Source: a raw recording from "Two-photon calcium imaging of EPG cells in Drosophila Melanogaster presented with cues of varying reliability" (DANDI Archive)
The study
The authors image EPG neurons, the head-direction cells of the Drosophila central complex, in head-fixed flies walking on an air-supported ball with a visual stripe and/or wind as direction cues. They ask how cue reliability shapes the head-direction signal and how cues are combined and learned.

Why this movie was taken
One of many recordings; wind is the only direction cue, in closed loop (it moves with the fly's turns), before a block pairing stripe and wind. Adult female, fly 40, 60D05/GCaMP7f; brighter means more calcium, a proxy for activity. The protocerebral bridge runs across the frame; each half maps all directions. Top: fluorescence, mean of 12 planes. Bottom: rise above each pixel's 20th percentile in this clip, more smoothed; leftover brain movement also shows there. 183 frames, 0 to 59.48 s, three volumes averaged per frame, in-plane motion corrected; no scale; may be rotated or mirrored. The excerpt had the most turning of three random stretches. Cumulative heading (degrees): 0 at 0 s, -16 at 1.5 s, 170 at 12 s, 351 at 22.5 s, 428 at 28.5 s, 579 at 37.5 s, 572 at 40.5 s, 429 at 42 s, 384 at 46.5 s, 646 at 58.5 s.

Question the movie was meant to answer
Where along the bridge is EPG activity over time, and how, if at all, does it relate to the fly's turning with only wind as a cue?

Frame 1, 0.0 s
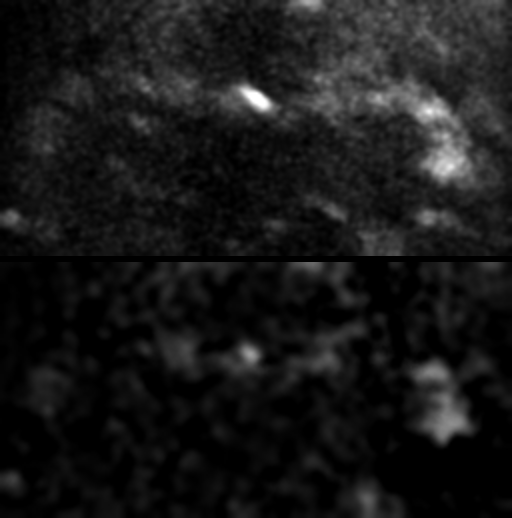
EPG neurons carry the fly's sense of direction. Each has dendrites in the ellipsoid body, where the population forms a ring, and sends an axon to one glomerulus of the protocerebral bridge. From other work, recurrent excitation and broad inhibition sustain one bump of activity on the ring, which appears in the bridge as two, one per half. Turning signals, carried largely by PEN neurons, push the bump around, while sensory inputs through ring neurons anchor it. Here, wind is the only external direction cue, so the experiment asks whether these pathways keep the bump tracking the fly's turns.

At this starting heading, EPG calcium is highest at the lateral end of one half of the bridge, where GCaMP7f is bright and also raised above its own baseline. The opposite half is much dimmer, with weak rises near its medial part and at its lateral edge. A lateral bump should have its partner near the midline of the other half, so the medial rise may be that partner, but it is barely above background. The compact midline spot stays uncertain: its raw brightness far exceeds its modest rise, so it may be largely constant signal or residual movement. One frame cannot show tracking.

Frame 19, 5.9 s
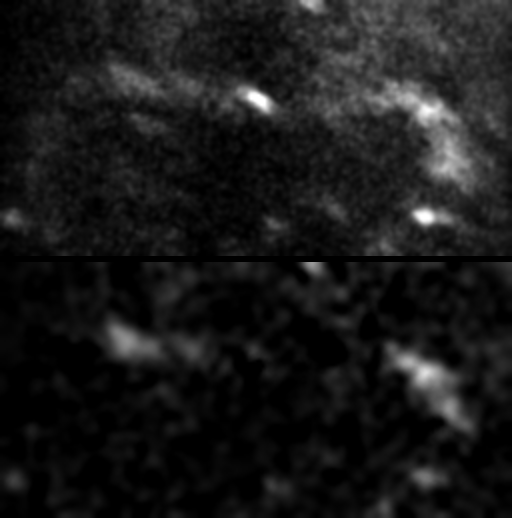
The EPG bump has begun to travel along the bridge, with both copies moving the same way. For about the first 4 s activity stayed mainly at the lateral tip of the brighter half, alongside a weak band spanning the midline. The tip almost vanished between 0.3 and 0.7 s and came back bright from 1.0 s, but a spot beyond the tip appeared over the same second, so depth movement probably explains part of that change. From about 4 s the lateral copy spread and moved medially up its arm, while activity in the other half left the midline and became a clear patch partway out. This supports the medial rise as the lateral bump's partner. The band's reach across the midline also fits, because the two ends of each half represent neighbouring directions.

The fly turned slightly negative by 1.5 s, then about 60° positive between 3 and 6 s, when the bump moved roughly two glomeruli (about 90 to 115°). The shift therefore accompanies the turn but exceeds it. It probably reflects PEN neurons pushing the bump, with or without wind anchoring it, which one shift cannot separate. The midline spot stays bright with little rise now, favouring mostly constant signal.

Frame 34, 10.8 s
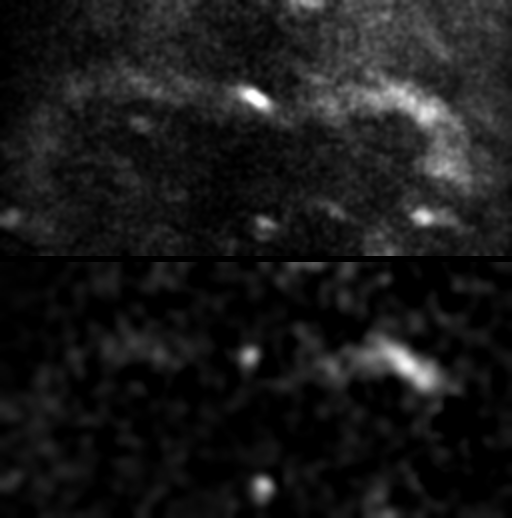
The EPG bump mostly holds its place over these 5 s although the fly keeps turning, and its strength changes more than its position. In the brighter half of the bridge, calcium partway along the arm strengthens to a maximum around 8.2 to 9.2 s, then weakens. Activity at the lateral tip fades, returns unevenly from about 8.5 to 10.1 s, and is gone by 10.8 s, when a weak shoulder reaches toward the midline. That leaves only a small, uneven medial shift.

The partner copy fades almost to background without clearly moving. Until about 9 s it weakens while the brighter copy grows, so a uniform rise in EPG drive is unlikely; unequal drive to the two halves or residual depth movement could explain it. After that both copies fade together.

Heading rises steadily, from 51° at 6 s to 142° at 10.5 s, about 20° per second and two glomeruli' worth of turning, so the fly did not pause. The bump had run ahead of heading by about 6 s, and heading now catches up with it. Slow turning drive may be too weak to move this bump, or wind may be holding it. The midline spot's rise at 10.8 s comes with a slight shift, so it is probably movement.

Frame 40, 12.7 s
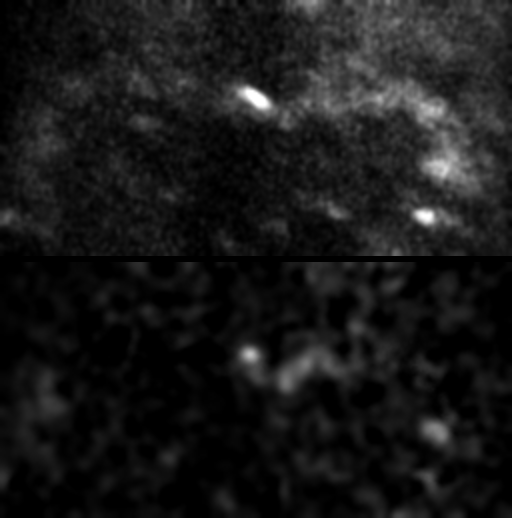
The EPG bump is on the move again, but as a weak, broad profile that changes hands along the arm instead of a compact peak sliding. In the brighter half of the bridge, calcium partway along the arm drops sharply by 11.1 s. A faint band then links it with the medial part, and by 12.4 to 12.7 s the medial end outlasts the old site. A faint patch on the lateral arm of the other half, seen on and off from 11.1 s, is where the partner should be if both copies kept moving the same way.

The lateral tip's rise flickers, so it may be movement, though a bump near the medial end could also recruit the tip, which represents neighbouring directions.

The bump has now crossed most of one half, more than the roughly 186° turned by 12 s would predict. That weakens a simple lag. Turning drive above unity gain or a wind-driven correction could explain it, but with so weak a bump the mismatch is tentative.

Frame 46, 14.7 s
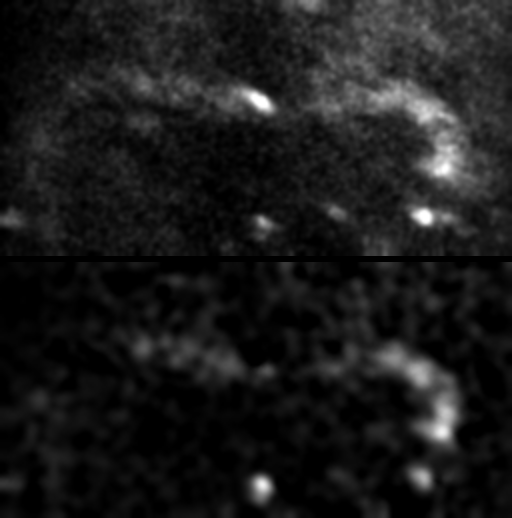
The EPG bump wraps around the ends of the bridge and strengthens. Until about 14.1 s, a weak medial band spans the midline, with the partner patch still lateral in the other half. In the brighter half, calcium at the lateral tip rises unevenly from 13.4 s. By 14.7 s it extends well up the arm as that half's medial part fades, while in the other half the lateral patch is gone and activity runs from the midline partway out.

This coordinated exchange is what a bump circling the ring predicts, so the tip's earlier flicker, which I suspected was movement, was probably partly real recruitment. A spot outside the bridge also brightens, so some gain may be depth movement.

The bump is back near its place at about 4 to 4.5 s, still covering the tip, so it has gone slightly more than one lap from its start. The fly turned about 100° between 12 and 15 s, its fastest turning so far, and the bump advanced about the same amount from 12.7 to 14.7 s as the fly turned roughly 70°. Stronger turning drive could explain both the travel and the growth. Over the whole turn the bump remains ahead: heading has gained only about 270° since 3 s, leaving a changed offset.

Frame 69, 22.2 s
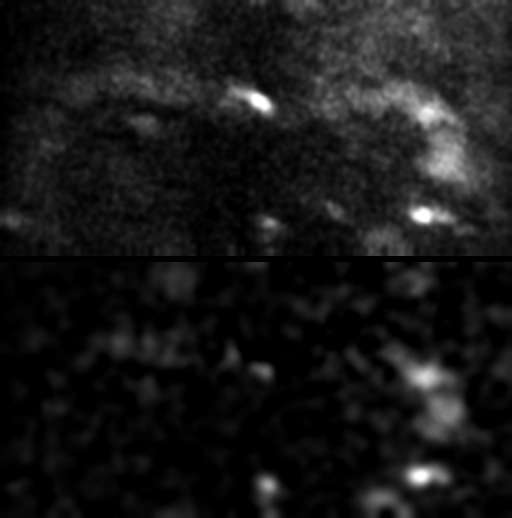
The EPG bump first follows the fly's turn up the lateral arm of the brighter half of the bridge, then settles there. From 14.7 to 18.3 s, calcium leaves the lateral tip and concentrates partway along the arm, where it is strongest, a shift of about one and a half glomeruli (roughly 65°). It then weakens, and by 20.3 s has spread back toward the tip by about one glomerulus, returning partway by 22.2 s. The partner remains a faint patch between the midline and partway out in the other half, reaching slightly farther out around 18.3 to 19.6 s. That fits a shift forward and back, but is near the noise.

Heading rises from about 260° to 338° between 14.7 and 18.6 s, so bump and fly move by similar amounts in the same direction. The fly then almost stops, gaining only 16° from 18 to 22.5 s, so the backward slip near 20 s is not explained by sampled turning. Drift of an unpushed bump, or a pull from wind, could produce it.

At 22.2 s both copies are weak while spots outside the bridge brighten, so depth movement may contribute. Heading is back almost at the starting direction and the bump near its starting arm, though more medial.

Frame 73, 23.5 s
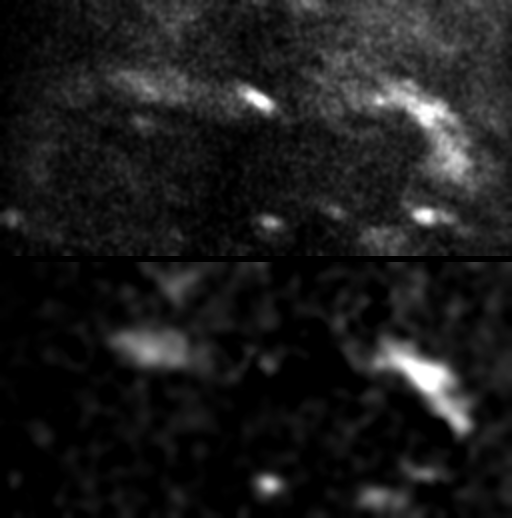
The EPG bump regains strength in both halves of the bridge while largely holding its place. In the brighter half, calcium rises along the lateral arm, most steeply between 22.9 and 23.2 s. It stays strongest partway along, with a weaker tail toward the tip and a slight medial extension. In the other half, the near-background partner becomes a clear patch partway out. The two copies grow together, unlike the opposite changes between about 6 and 9 s, which fits stronger drive to the same EPG population amplified by recurrent excitation.

The fly, almost still since 18 s, starts turning again, from 351° at 22.5 s to 388° at 24 s, about 25° per second. In other work, EPG peaks in the bridge rose with turning speed, and the bump was strong in actively walking flies (PMC5440168), so renewed movement is a plausible cause. The spot beyond the lateral tip dims as the bridge brightens, so part of the gain may be the brain returning in depth.

The turn would amount to roughly 25° by now, about half a glomerulus. The bump's own medial shift is of that order or less, too slight to show tracking.

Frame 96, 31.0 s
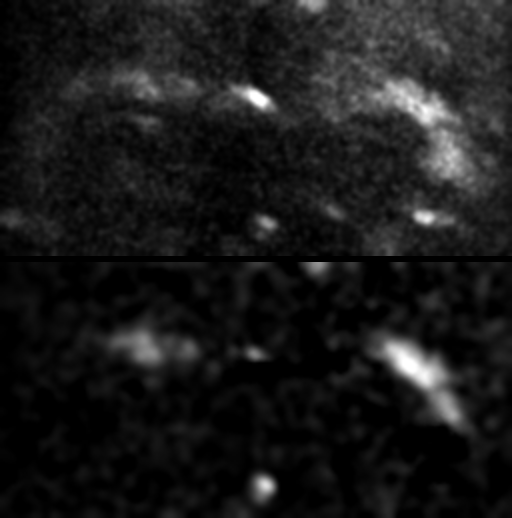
The EPG bump stays on the lateral arm of the brighter half of the bridge, rocking around one place instead of travelling. By 26.1 s its tail toward the tip has nearly gone and calcium is concentrated partway along the arm. It then swings out and back twice: activity spreads laterally by 27.5 s, is concentrated partway along again at 29.1 s, is strongest nearer the tip at 29.7 s, and returns partway along by 31.0 s. The partner behaves compatibly: its patch extends toward the midline when the brighter copy is lateral, at 27.5 and 29.7 s, and is more compact and farther out at 26.5, 29.1 and 31.0 s. Matching shifts in both halves suggest real wobble of one bump, by less than a glomerulus, though the partner is faint.

Heading gains about 70° between 23.5 and 31.0 s, more than one and a half glomeruli, yet net displacement is close to zero. The offset between bump and heading has therefore changed, weakening the return near 22 s as evidence for tracking. Turning drive may be under-integrated, since the turn is slow, or wind input may be holding or correcting the bump; this interval cannot separate them.

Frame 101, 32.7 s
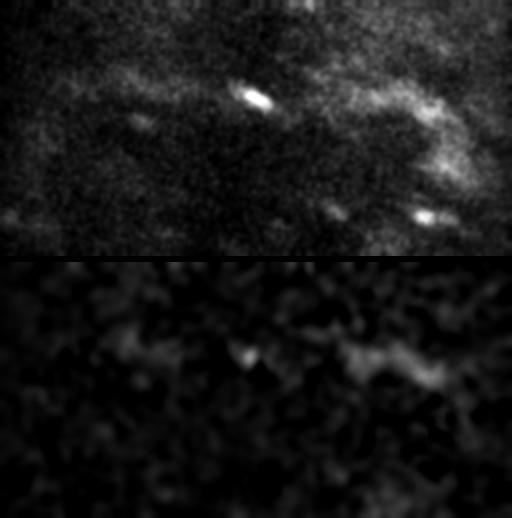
The EPG bump weakens in both halves of the bridge and its remaining activity spreads medially, much as when it began to travel around 11 to 12.7 s. In the brighter half, calcium is still concentrated partway along the arm at 31.4 s, then falls steeply by 31.7 s. As it fades, a medial shoulder appears and the tail toward the tip disappears, leaving a broad, faint profile by 32.7 s. The partner fades to near background, with at most a slight lateral drift at first, the direction expected if both copies move together.

The paired fading suggests that EPG neurons lost shared excitation or met more inhibition, and the falling signal also includes GCaMP7f decay. Depth movement may add to it, but a spot outside the bridge vanished by 31.4 s, before the main fade.

Heading rises from 428° at 28.5 s to 579° at 37.5 s, and the medial shift matches the direction seen during the first positive turn. This fits turning drive restarting the bump, but uneven fading could mimic so small a shift.

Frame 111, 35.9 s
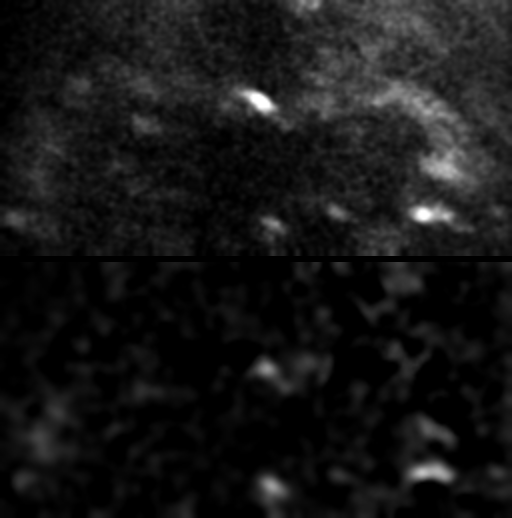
The weak EPG bump resumes travelling around the ring, in the same direction as during the first positive turn. In the brighter half of the bridge, calcium stays broad along the middle of the arm until 33.7 s. By 34.3 s it has split, with a medial part reaching the midline and a remnant partway along the arm, and by 35.0 s both have nearly faded. From 34.3 s a faint patch appears on the lateral arm of the other half and persists to 35.9 s, where the partner should be if both copies shift together. This makes the medial drift I doubted at 32.7 s more likely real.

The fly turns 151° positive between 28.5 and 37.5 s, so PEN drive probably pushes the bump, though wind could also be pulling it.

The late rise near the lateral tip would fit wrap-around, but spots outside the bridge brighten and shift too, so movement is an equally good explanation. The low amplitude makes the bump's exact position, and any comparison of gain, unreliable.

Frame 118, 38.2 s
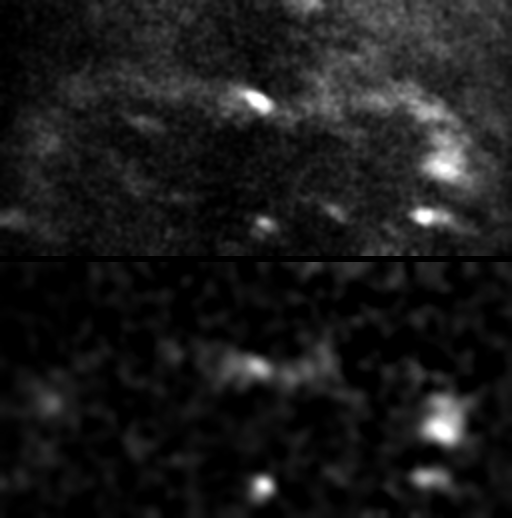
The EPG bump wraps around the ends of the bridge again and regains strength. In the brighter half, calcium at the lateral tip grows steadily from 36.3 to 37.6 s, then spreads a short way up the arm by 38.2 s. In the other half, the lateral patch fades by 37.6 s as an uneven band strengthens around the midline; a weak lateral rise at 38.2 s does not fit one clean bump. The tip keeps growing while the spot just beyond it does not, so the late rise I left open at 35.9 s was probably real recruitment. Another spot outside the bridge brightens, so some movement remains.

The bump has now made roughly two laps from its starting tip, while heading reached only 579° by 37.5 s, about 1.6 laps. That suggests turning drive with gain somewhat above one, or wind-driven jumps in offset, though the weak stretches make the count tentative. Net heading barely changes from 37.5 to 40.5 s, so the late spread up the arm may reflect calcium lag or growth rather than further turning.

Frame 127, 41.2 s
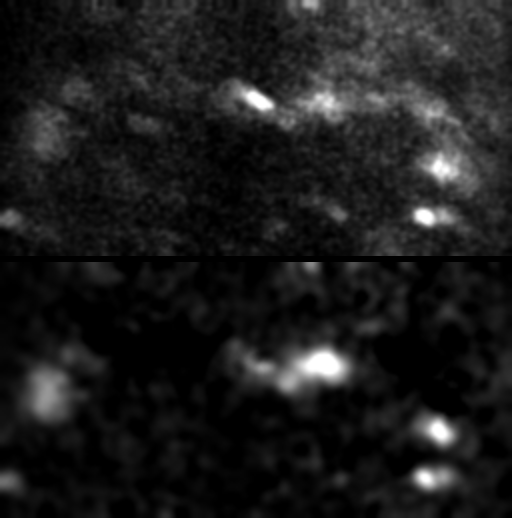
The EPG bump backs across the ends of the bridge, opposite to its earlier travel, then strengthens abruptly. From 38.6 to 40.5 s, calcium at the lateral tip of the brighter half weakens while a medial patch grows there. In the other half, activity near the midline fades as the lateral patch strengthens. That patch looked inconsistent with one bump at 38.2 s, but now looks like the start of this return. By 41.2 s the medial and opposite lateral patches are much brighter, while the tip persists, perhaps as a broad bump spanning neighbouring directions.

Heading falls from 572° at 40.5 s to 429° at 42 s, so the brightening coincides with a fast reversal, when turning drive to EPG neurons is probably strong. The slower shift began earlier, with only 7° of net turning from 37.5 to 40.5 s; wind may have been correcting an overshoot. Spots outside the bridge also change, so depth movement may contribute, especially at the tip.

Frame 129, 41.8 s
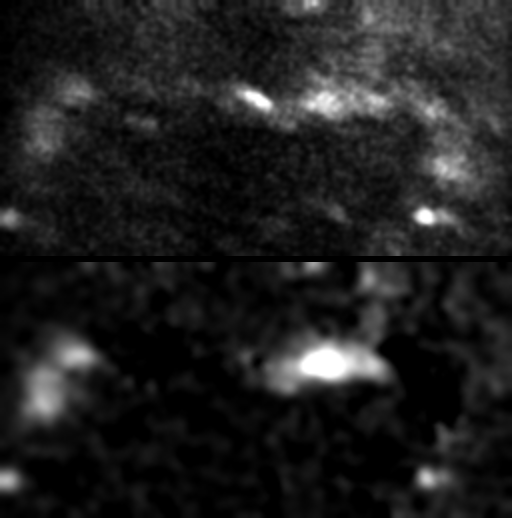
The EPG bump is now clearly moving backward around the ring, with both copies shifting the same way, opposite to their travel in positive turns. In the brighter half of the bridge, the strong medial patch barely shifts its peak, but a shoulder grows laterally along the arm by 41.8 s. In the other half, activity extends from the lateral patch medially up the arm. Behind the bump, calcium fades at the lateral tip and just across the midline, so the tip activity at 41.2 s was probably partly its trailing edge; the spot beyond the tip also dims, so depth movement may add to that loss.

The fly turns 143° negative between 40.5 and 42 s, making this the clearest match yet between turn direction and bump direction. In other work, PEN neurons excite EPG neighbours on the bump's leading side, which would produce such shoulders. The peak's smaller shift may reflect calcium lag or low gain, and wind could also contribute.

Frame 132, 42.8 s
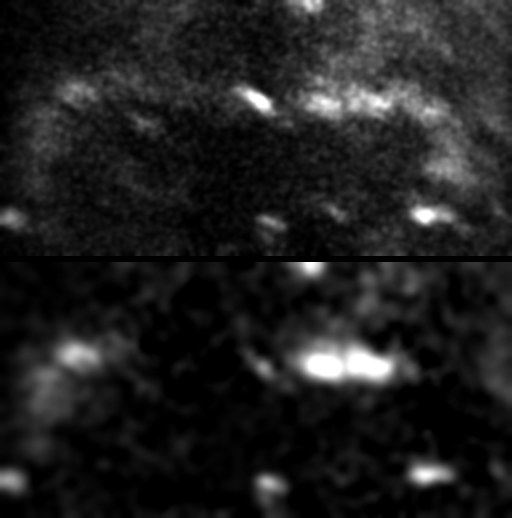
The EPG bump keeps moving backward around the ring, handing activity from one group of neurons to the next instead of sliding as a fixed peak. In the brighter half of the bridge, the lateral shoulder strengthens steadily until, by 42.8 s, it nearly matches the medial patch, while the weak tail toward the midline thins. In the other half, calcium fades in the more lateral part of the patch and persists in the medial part, so both copies still shift the same way. The two peaks are probably neighbouring glomeruli with the bump straddling them.

Most of the sampled 143° reversal was over by 42 s, but the fly is still turning the same way, by 27° between 42 and 43.5 s. That continuing turn can account for much of the further shift, with calcium lag perhaps adding to it; the two cannot be separated here. The bump's centre has moved a little over one glomerulus since 41.2 s and roughly two since 40.5 s, less than the turn, hinting at low gain or an offset change. Spots outside the bridge brighten by 42.8 s, but depth movement would not readily produce matched shifts in both halves.

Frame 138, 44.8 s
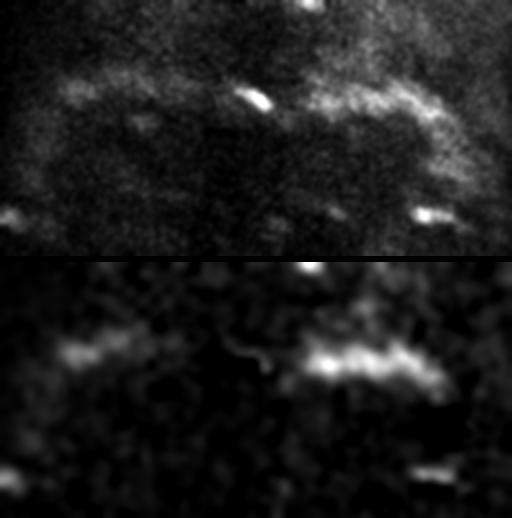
The EPG bump keeps drifting backward around the ring, but more slowly, becoming broader and weaker as it goes. In the brighter half of the bridge, the two strong neighbouring patches hold until about 43.5 s. The more lateral one then briefly leads as both fade, and a faint extension farther out becomes a clear third patch by 44.8 s. In the other half, calcium drains from the lateral arm and survives near its medial end, with a weak extension toward the midline, so both copies still shift the same way.

New lateral EPG neurons are recruited more than 2 s after the fast reversal, too late for calcium lag alone. The fly's negative turn has slowed to about 7° per second after 43.5 s, reaching 391° at 45 s. This slow turn probably supplies some of the push, but the bump's centre shifts by about 30° against roughly 20° of turning, so it may be recovering part of the distance it fell short during the reversal; wind could also be correcting it. Fading of the older patches probably reflects weaker turning drive plus GCaMP7f decay. Spots outside the bridge dim too, so depth movement may exaggerate the loss.

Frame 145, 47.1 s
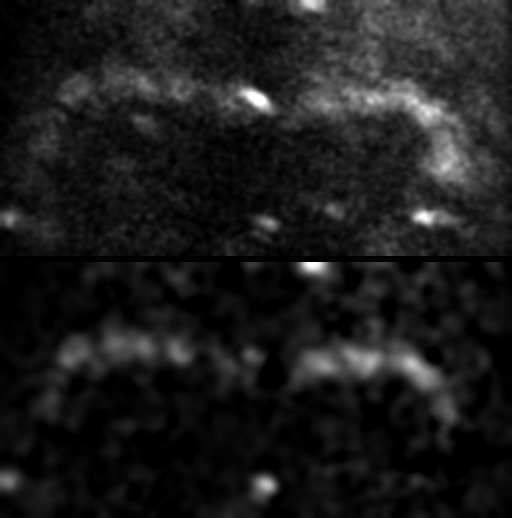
The EPG bump creeps further backward around the ring while flattening into a broad, weak profile. In the brighter half of the bridge, the most medial patch loses its lead by 45.1 s and the middle patch dominates through 46.4 s. By 46.7 s the lateral patch leads and a faint tail appears farther down the arm toward the tip, though by 47.1 s all are dim and similar. In the other half, calcium spreads from the lateral arm medially and becomes a chain of faint patches, so both copies again shift the same way.

Turning no longer explains this shift well. The fly turned only 7° further negative between 45 and 46.5 s and then began turning positive, gaining 44° by 48 s, yet the bump's centre moved back about one glomerulus, mostly after 46 s. The bump may be drifting or catching up with the reversal, or wind may be pulling it. Since 41.2 s it has moved about three glomeruli, while the fly turned 188° negative between 40.5 and 46.5 s, about four; this late movement narrows the mismatch. The flattening leaves position less certain, and a spot below the bridge brightens from about 46.1 s, so depth movement may contribute.

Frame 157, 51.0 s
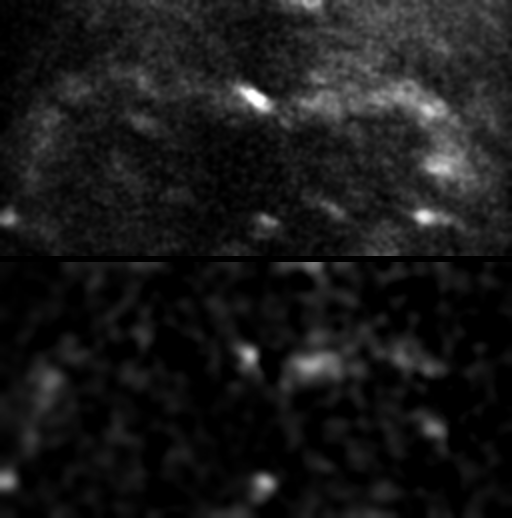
The EPG bump finishes its backward drift, briefly regroups, then weakens and probably jumps forward. In the brighter half of the bridge, the broad profile condenses onto the lateral arm and peaks around 48.4 to 49.3 s, with a tail reaching the tip by 49.7 s. In the other half, the chain of faint patches gathers into one partway out. This sharpening is what recurrent excitation with broad inhibition would produce from a diffuse profile.

From 50.3 s the lateral activity fades as a medial patch appears, and by 51.0 s that patch leads while the other half shows only a faint lateral patch. These complementary positions match the weak forward passages near 12.7 and 35.9 s.

The fly turns positive almost throughout, from 384° at 46.5 s to 456° at 49.5 s and 475° at 51 s. The bump first stays put or slips slightly backward during most of that turn, then appears to jump about three glomeruli in 1 s while heading gains only about 13°. The total displacement roughly matches the turn, so this looks like delayed catching up, by accumulated turning drive or a wind-driven reset, not smooth tracking. The midline spot and one below the bridge brighten too, so movement may contribute, and the isolated tip signal is uncertain.

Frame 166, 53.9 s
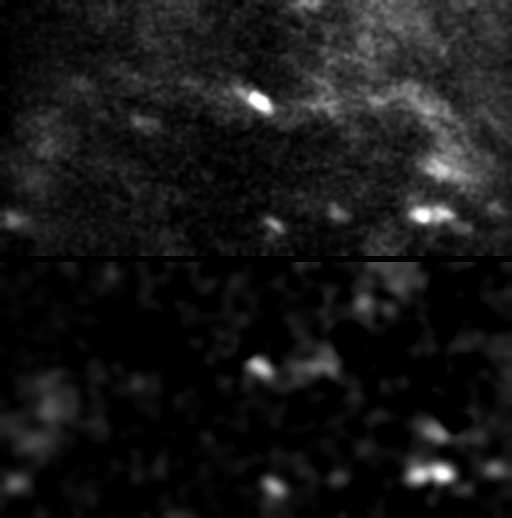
The EPG bump settles briefly at the place it had just reached, then fades without clearly travelling on. In the brighter half of the bridge, leftover activity on the lateral arm is gone by 51.6 s, and the medial patch holds through about 52.3 s before weakening. The partner on the lateral arm of the other half strengthens until about 52.3 s, then becomes diffuse and spreads slightly toward its tip. A sustained pair at complementary positions makes the forward jump suspected at 51.0 s more likely real.

The fly pauses too: heading is 475° at 51 s and 473° at 52.5 s, so a stationary bump is what tracking would predict. It then turns about 25° positive by 54 s. The partner's outward spread is in the forward direction and the bump's centre shifts by no more than half a glomerulus, compatible with that small turn, though the medial patch does not clearly move toward the midline.

Both copies fade together, which suggests falling shared drive, but spots beyond the tip brighten strongly from 52.9 s. Depth movement probably contributes, and the flickering tip signal cannot be read as wrap-around yet.

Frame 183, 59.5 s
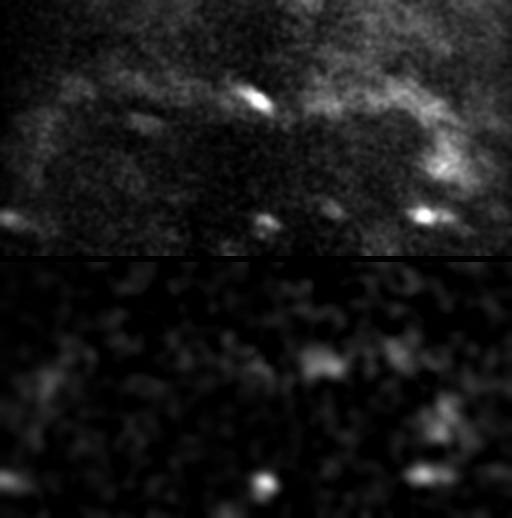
The EPG bump broadens and begins, incompletely, to wrap forward around the ends of the bridge. In the brighter half, the medial patch strengthens by 54.9 s and by 56.9 s the band spans the midline, while the lateral tip, flickering until 55.9 s, grows to 57.5 s. The spot beyond the tip weakens over most of that time, so this tip signal is probably real recruitment. By 58.5 to 59.5 s activity extends up the arm from the tip and the other half's lateral patch fades, as forward travel predicts. The lingering medial patch and weak midline partner leave the handover unfinished.

The direction fits the fly's positive turn, but the distance does not. Heading gains 146° between 54 and 58.5 s, over three glomeruli, while the centre of activity moves less than one. The bump may be lagging, as it did before its jump near 50 s, or turning drive may be failing to move so weak a bump. It is near its 37.5 s place, although heading is 67° greater; its breadth makes that comparison uncertain.

Overall, bump direction usually follows turn direction, but distance and offset agree loosely. Turning drive explains much of this; wind's contribution cannot be isolated here.

